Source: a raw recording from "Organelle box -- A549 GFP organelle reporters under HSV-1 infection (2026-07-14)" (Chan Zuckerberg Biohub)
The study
The archive films live A549 human lung adenocarcinoma cells, each well carrying one GFP-tagged organelle marker, uninfected or given mCherry-tagged herpes simplex virus 1 (HSV-1) at MOI 3. For this marker there are 32 infected fields (wells C1, D1) and 16 uninfected fields (A1, B1).

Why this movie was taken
It is one field of a systematic collection, not chosen for what it shows, and may be uneventful. Four panels show the same field: top left, GFP-tagged NCLN (endoplasmic reticulum marker), maximum projection that may not span the cells' whole depth; top right, label-free phase reconstructed from brightfield, one plane; bottom left, viral mCherry, which fills infected cells, one plane; bottom right, Hoechst (DNA), one plane. Spinning-disk confocal, 0.351 µm per pixel. Seven frames, at 0, 3, 6, 9, 12, 15 and 18 h after virus was added; cells can move, divide or detach unseen between frames. Contrast is fixed, fluorescence has gamma 0.7 and the brightest parts can saturate. No correction for bleaching, drift or focus was added.

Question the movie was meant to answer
Over 18 h after virus is added, do the ER marker, cell shape, viral mCherry and nuclear DNA stain change, and if so when and in which cells?

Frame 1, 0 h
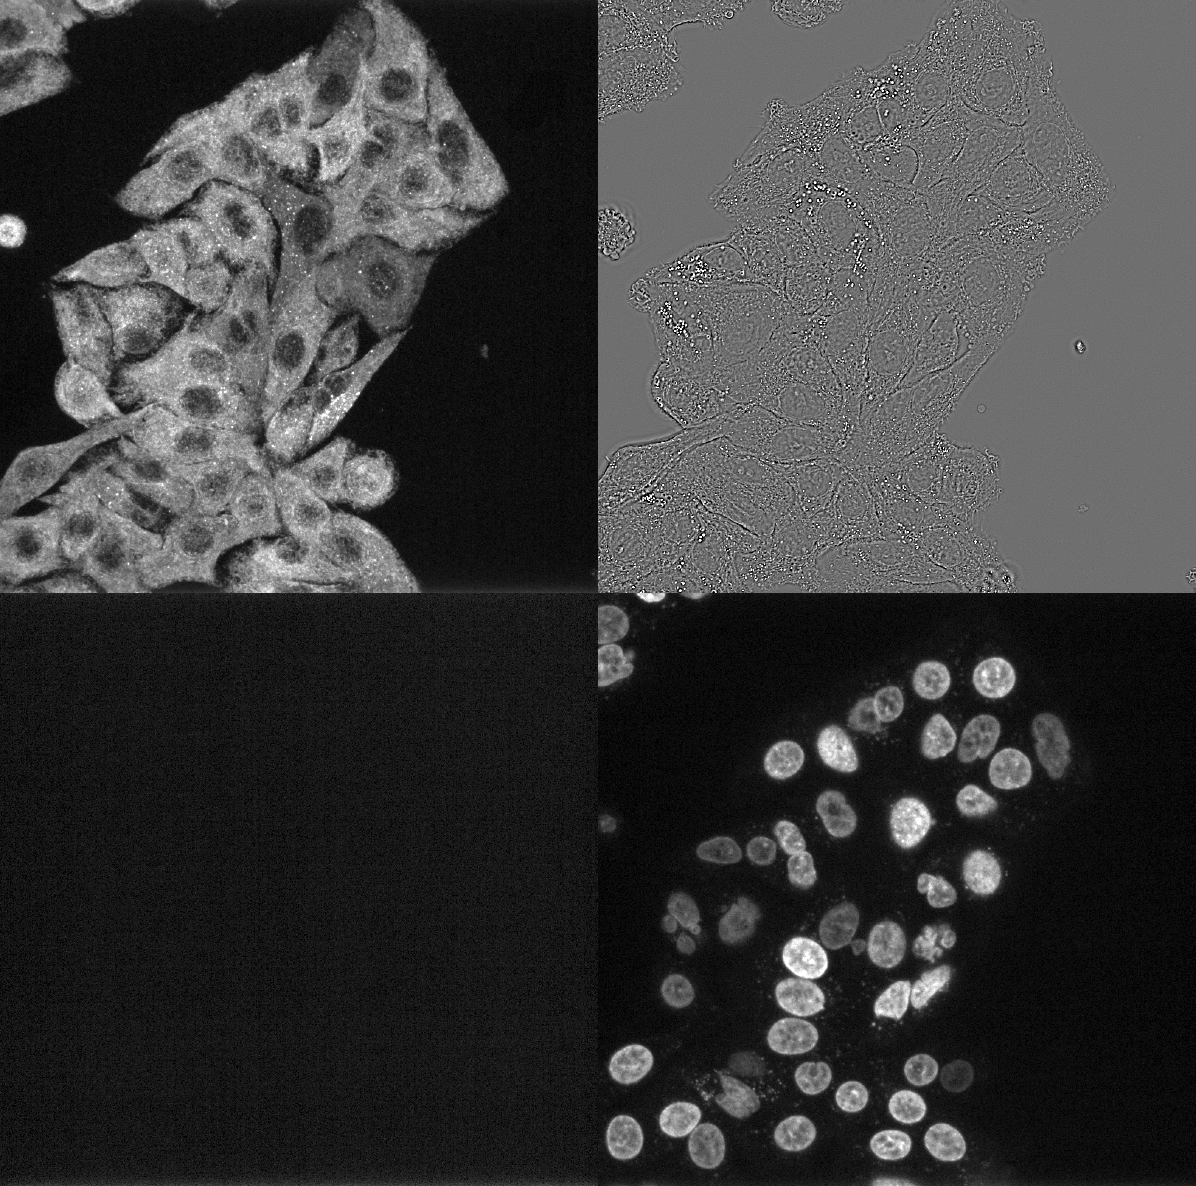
These A549 cells, from a human lung adenocarcinoma line, form a cohesive epithelial island with free edges, and the virus has only just been added. NCLN (nicalin) is an ER membrane protein that in other work belongs to a translocon complex helping multipass membrane proteins insert. Its GFP tag fills the cytoplasm as a fine mesh and leaves the nuclei dark, as expected for a spread, intact ER. A few cells are much dimmer, so expression varies, and some carry bright puncta of unknown identity.

HSV-1 normally delivers its genome into the nucleus, where it transcribes and replicates DNA and assembles capsids, pushing host chromatin aside. Its glycoproteins are made at the ER, and capsids exit through the nuclear envelope, which is continuous with the ER. The experiment therefore asks whether ER, chromatin and cell shape change as viral mCherry accumulates.

No cell shows mCherry above background, so no detectable viral expression has begun. Most nuclei are smooth ovals with textured chromatin, and most cells are flat and joined to neighbours. A few nuclei are lobed or fragmented and a few cells are rounded. These abnormalities precede any plausible viral effect, probably reflecting the line's genomic instability, division or stress, and should not later be credited to infection.

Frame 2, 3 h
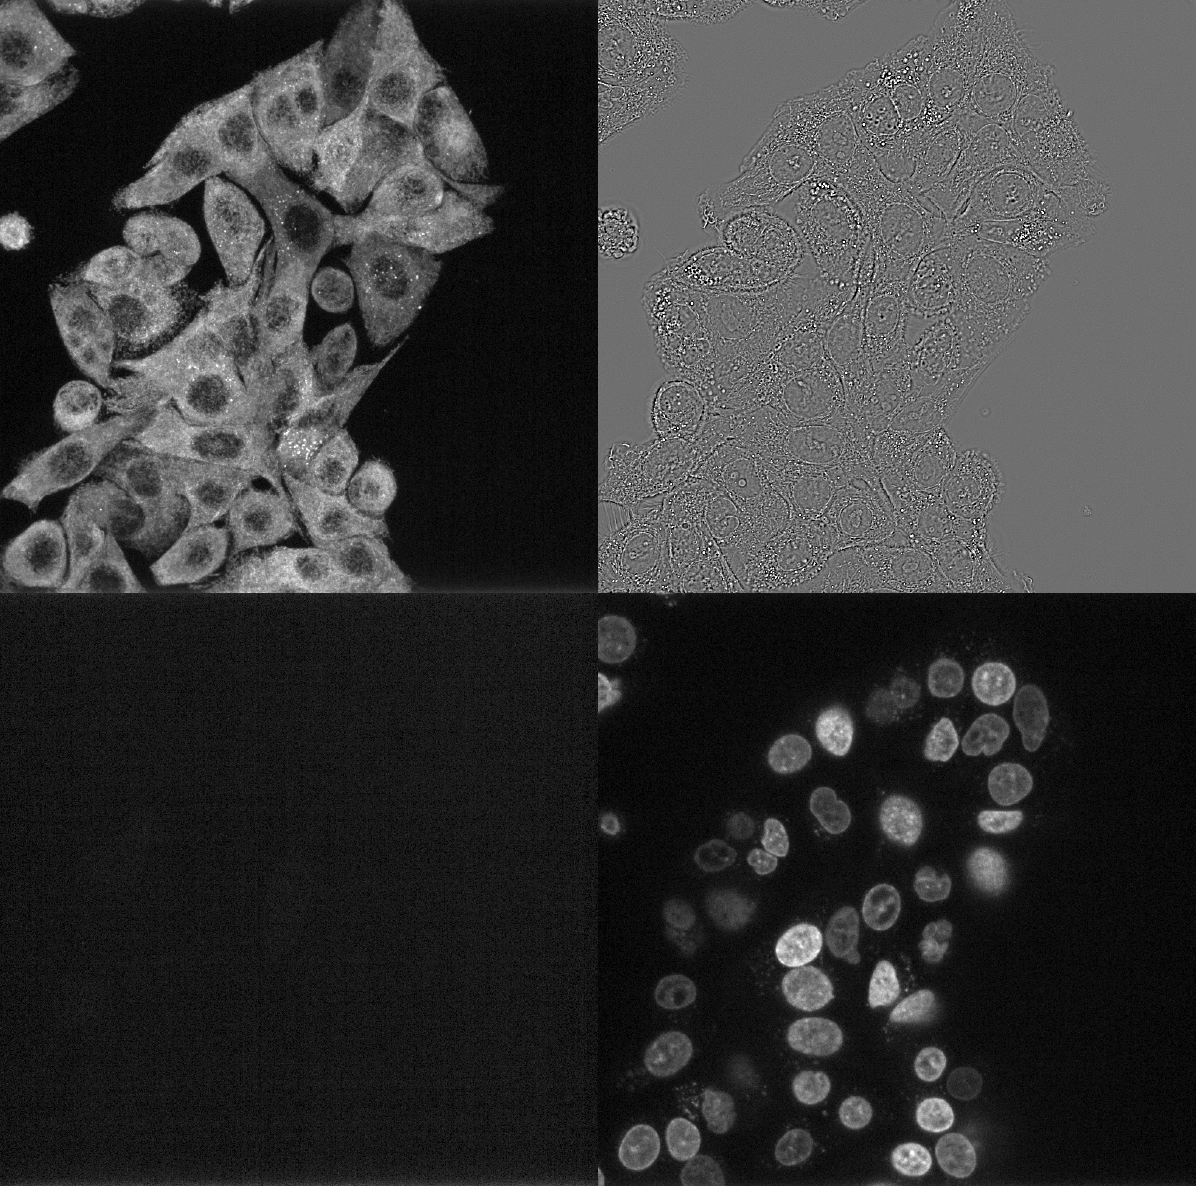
Many cells are drawing in and loosening from their neighbours while viral expression is at most barely detectable. Gaps have opened in the NCLN-GFP sheet, especially through the middle and left of the island. Several spread cells have become compact ovals or near-spheres, including a small round cell beside the dim, large-nucleated one, while others stay spread and joined. Phase shows thicker, sharper rims on some of these cells, which supports rounding of the cell body. Contracting actomyosin and weakening adhesion would probably produce this.

Viral mCherry is just above its 0 h level in part of the left of the island and in the centre, too faint to see without smoothing; most cells remain at background. Retraction is therefore broader than detectable expression. The infected island's ER-covered area slips from 54% to 51% of the field, whereas it grows from 68% to 72% in a focused uninfected field, so ordinary culture drift does not explain the loosening. Entry or immediate-early HSV-1 genes could act before the reporter is visible, though a non-viral effect of the inoculum is not excluded.

The ER still fills the cytoplasm and surrounds dark nuclei, so it follows cell shape without clear collapse. One cell has a dense cluster of bright puncta, but similar puncta existed at 0 h. Most nuclei keep smooth outlines and textured chromatin; Hoechst dims in uninfected cells too.

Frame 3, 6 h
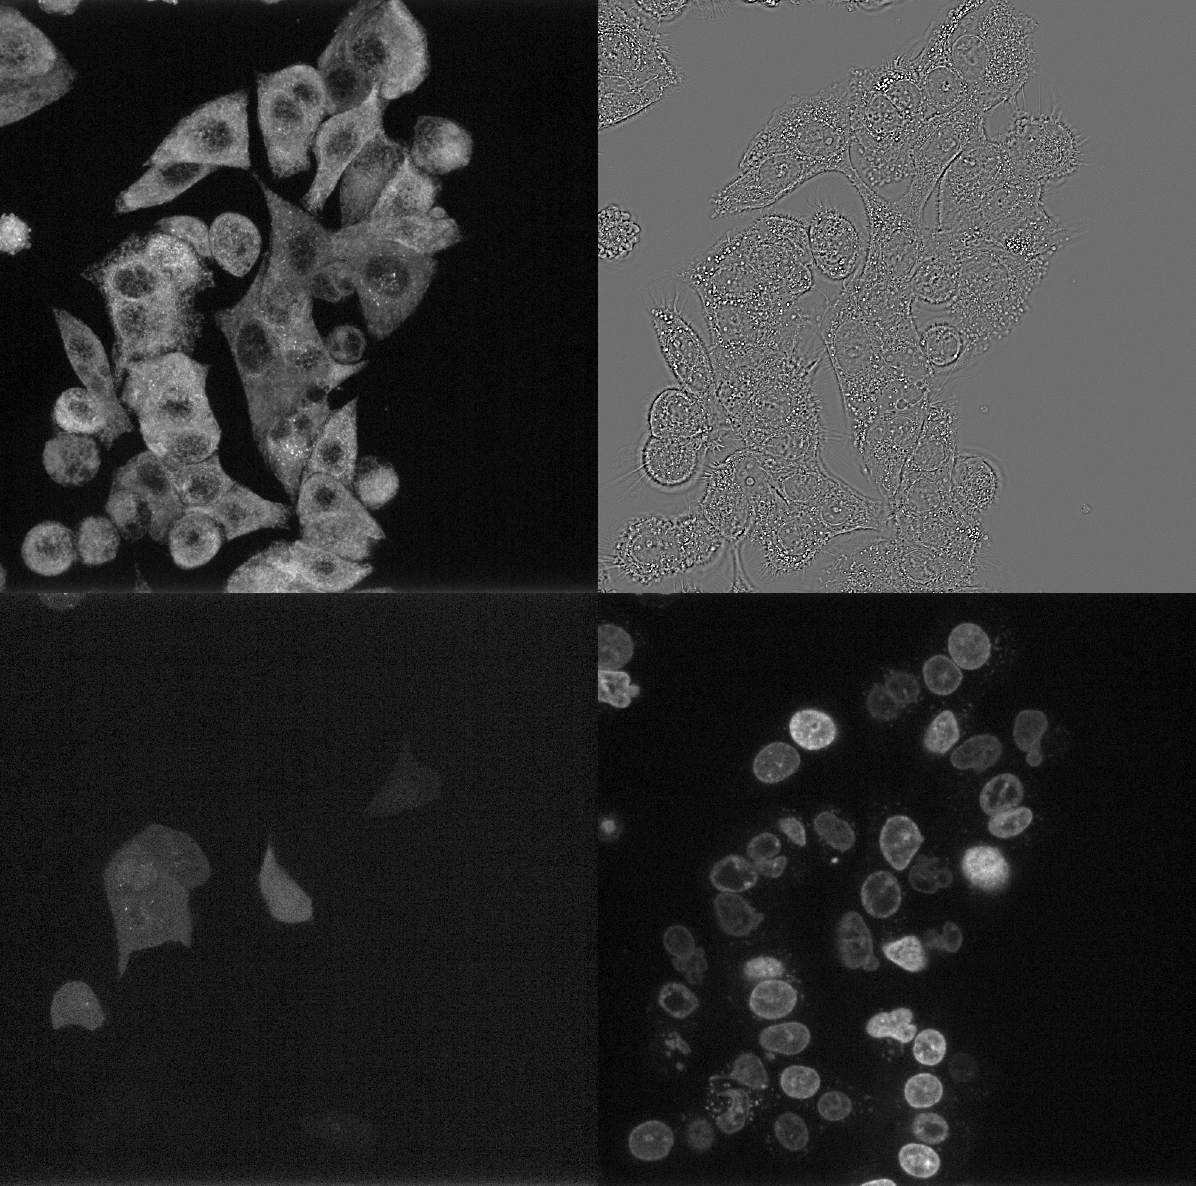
A minority of cells now express viral genes strongly enough to detect. mCherry has risen above background in a left-hand cluster, in a spread central cell and in a round cell at the left edge, and very faintly in a few others. Such staggering is usual for HSV-1: in other cells given one inoculum, reporter onset differed by more than 3 h, attributed mainly to events inside the nucleus (PMC5671993).

Retraction has gone further and does not track the reporter. A deep gap now splits the island, and more cells are spherical, some fringed by thin retraction fibres in phase. ER-covered area has fallen from 54% of the field at 0 h to 39%, while over the same 6 h it grew in all three uninfected fields examined. Loss of spread is therefore associated with virus exposure, although most round cells lack detectable mCherry and several positive cells stay spread. Infection below reporter detection or another effect of the inoculum could explain the negative round cells.

Several positive cells have nuclei with dim interiors and Hoechst-bright rims, including the round left-edge cell. Viral replication compartments displacing chromatin would fit, but similar mottling existed at 3 h, and focus differs. NCLN-GFP still surrounds nuclei without evident ER collapse, even in positive cells.

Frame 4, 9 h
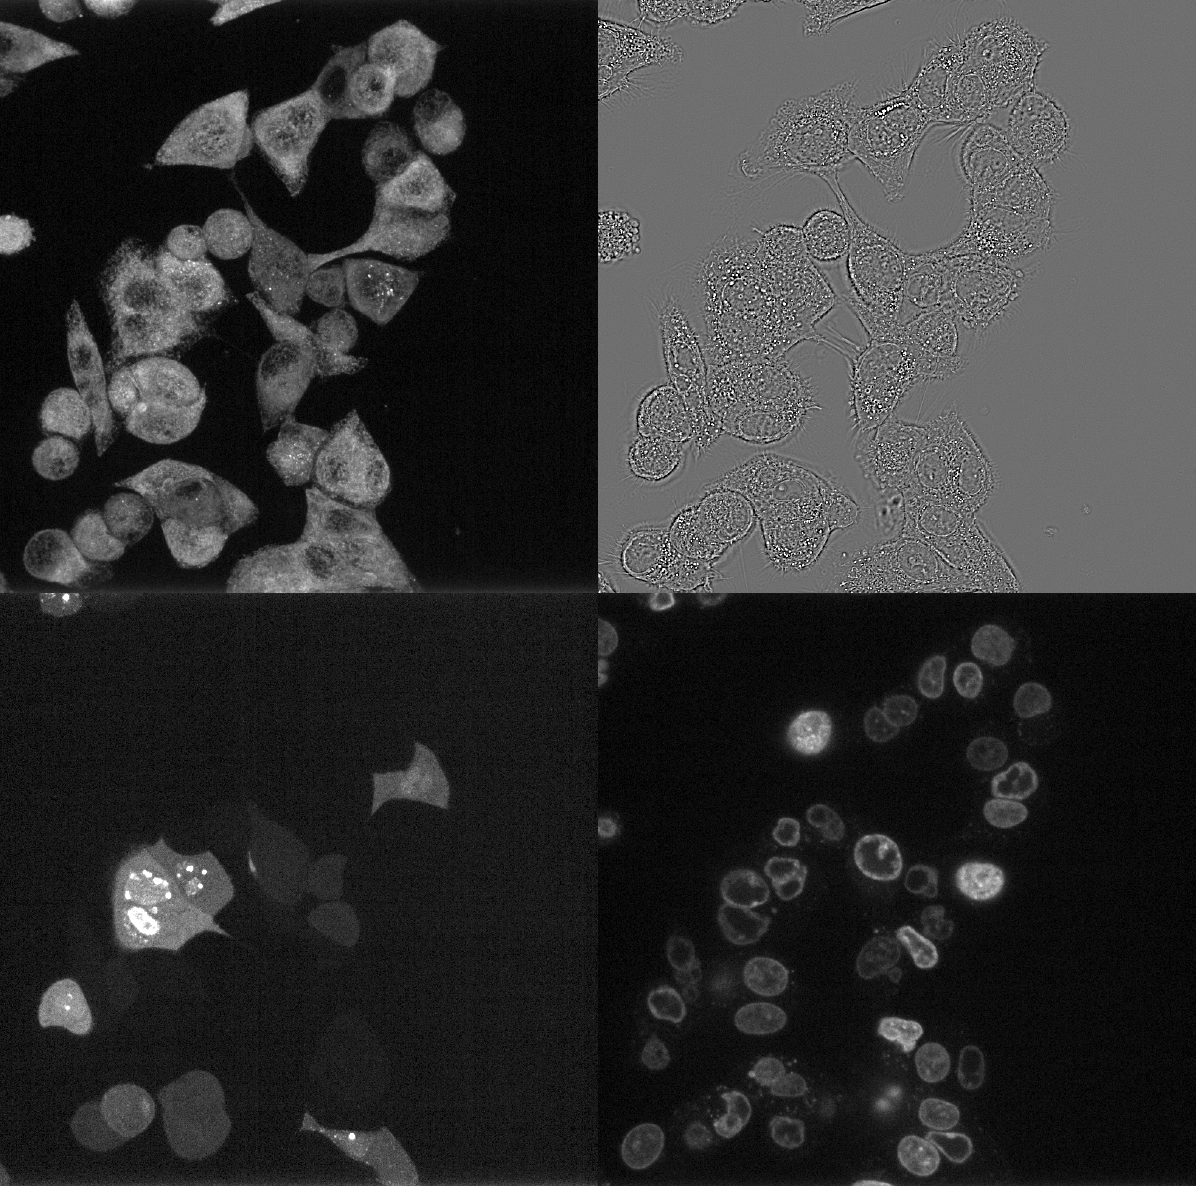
Infection has moved into a phase consistent with viral genome replication in the earliest positive cells. In the left-hand cluster mCherry is much brighter and concentrates in large intranuclear foci, within nuclei whose interiors are now Hoechst-poor with chromatin pushed to the rim. In other cells chromatin moves to the periphery as replication compartments expand (PMC6832731), so the coincidence strengthens the 6 h suggestion. The foci suggest the reporter is partly bound to a viral protein, probably one recruited to replication or capsid-assembly sites. The central spindle cell already has a hollow, rimmed nucleus with only faint mCherry and no foci.

More cells are faintly positive, including lower cells already rounding at 6 h, so some retraction preceded detectable expression in infected cells. Other round cells remain negative. The central cell positive at 6 h is gone along with its nucleus, leaving only a bright sliver beside the spindle cell; it probably detached or lysed, or moved out of the plane.

The island is breaking up: cells compact further, leaving thin tethers. NCLN-GFP fills the compacted bodies and now covers many nuclei that it left dark at 0 h; in projection, a rounded cell stacks ER above and below its nucleus, so this need not be ER damage. The brightest cells remain fairly spread, with granular, frayed ER margins already present at 6 h, and no clear collapse.

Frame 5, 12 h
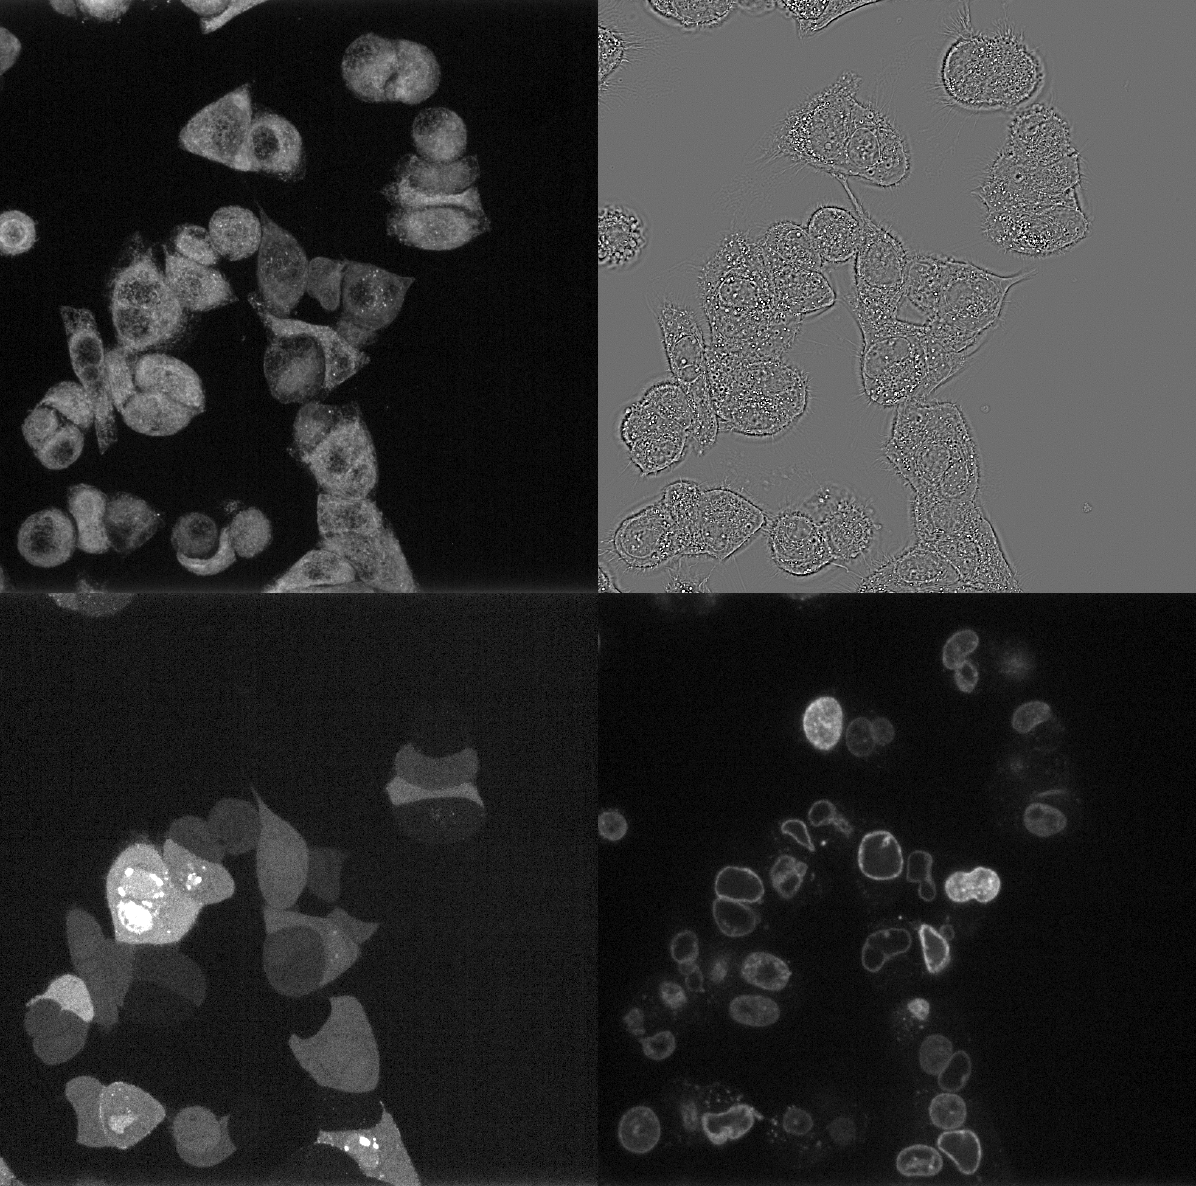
Infection is spreading through the population and deepening within cells. Many cells that were negative or barely positive at 9 h now express mCherry, including the central spindle cell, its lower neighbours and a large cell in the lower chain; roughly two thirds of nuclei now lie in positive cells. In the left-hand cluster the nuclear foci have enlarged and partly merged, and a lower-left cell has gained a nuclear mCherry mass where Hoechst is pushed to the rim. In that cell and in the lowest chain cell, small puncta also dot the cytoplasm and cell edge, possibly capsids or virions moving outward.

The central spindle cell's nucleus, already hollow at 9 h, stays Hoechst-rimmed while its diffuse mCherry brightens. Chromatin displacement therefore does not require visible foci, which may instead mark a later stage such as capsid assembly. Two cells without detectable mCherry keep bright, filled nuclei and remain spread.

The right-hand group has lost its long tether and compacted, probably through continuing adhesion loss and contraction, and a faintly positive lower cell group has shrunk into rounded bodies. Some round cells remain negative, so rounding still does not report infection cell by cell. NCLN-GFP still fills the cytoplasm; the ER shrinks with the cell rather than visibly collapsing.

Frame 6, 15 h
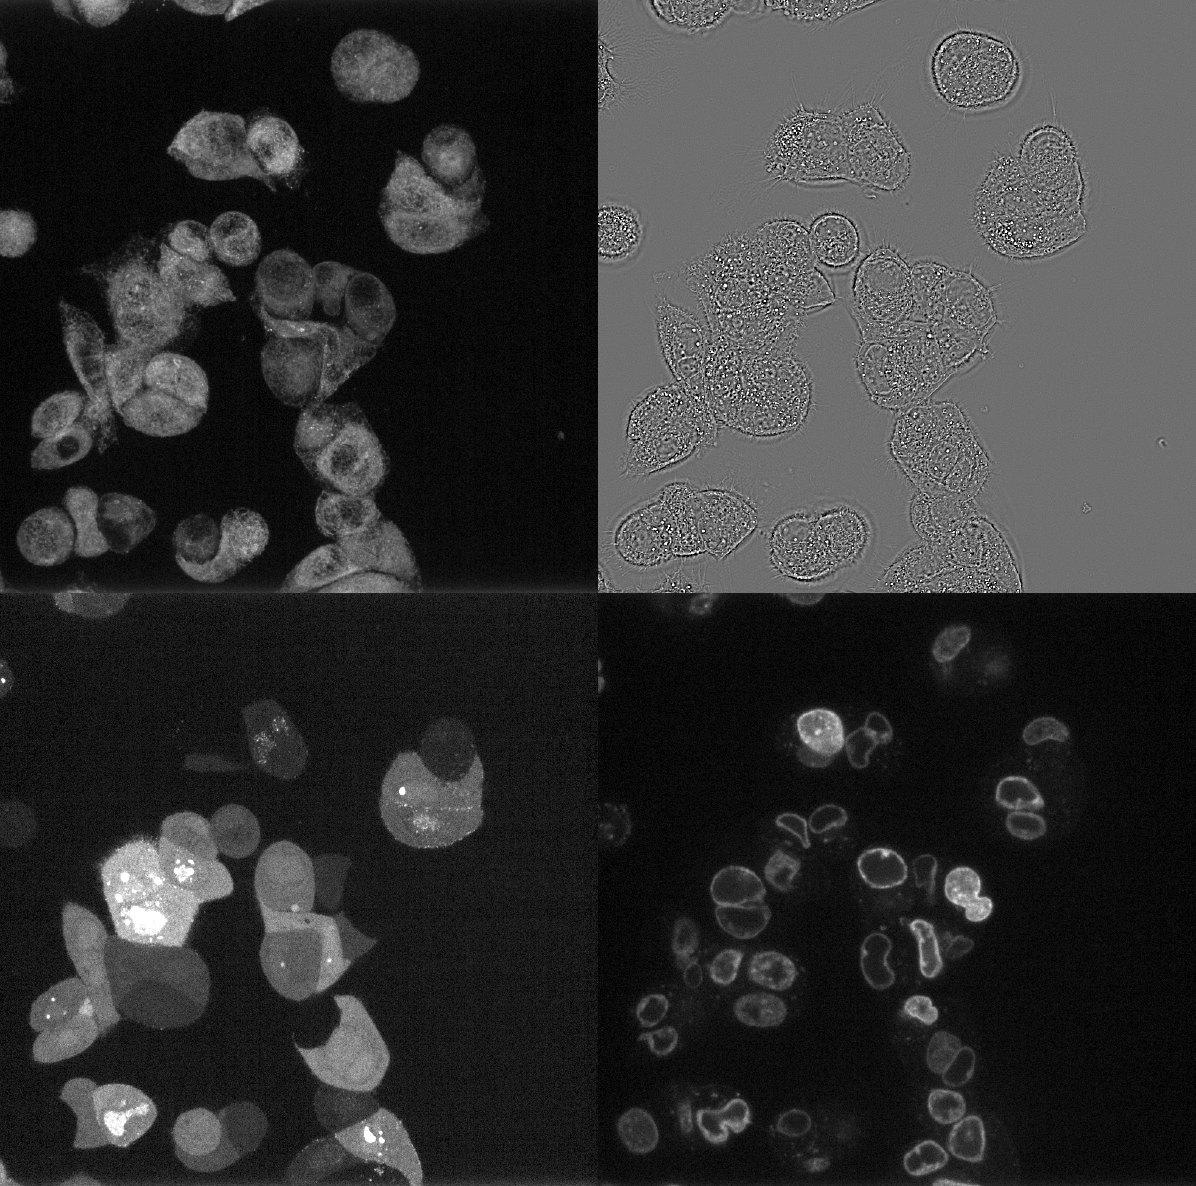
Infection is reaching late entrants while puncta suggestive of outward-moving virus appear in more of the early cells. In the upper pair, one cell turns mCherry-positive with speckled foci over its nuclei, which become rim-stained and hollow, all since 12 h. A faintly positive strip shows that a third cell lies beneath the pair, while the bright-nucleated neighbour stays negative with a filled nucleus. New single foci appear in the central and lower-left cells, but one plane cannot date them. Foci can thus appear within 3 h of detectable expression in one cell, whereas the central spindle cell shows hours of diffuse signal.

In the bright left cluster, mCherry puncta now stud the cytoplasm and cell edge, as in two other cells at 12 h, suggesting capsid or virion egress. NCLN-GFP outlines its nuclei less clearly, which may reflect ER disturbance or cells stacking in projection.

In the right-hand group, mCherry that differed about twofold between neighbours is now closer, though still a step, around two nuclei, with a row of puncta between them. Both cells have brightened. HSV-1 glycoproteins can fuse cells, so this may be an early syncytium; the remaining step and NCLN boundary fit better two cells with virions gathered at their junction.

The central spindle cell has rounded, as has one negative cell with a bright, lobed nucleus, so rounding still occurs without detectable expression.

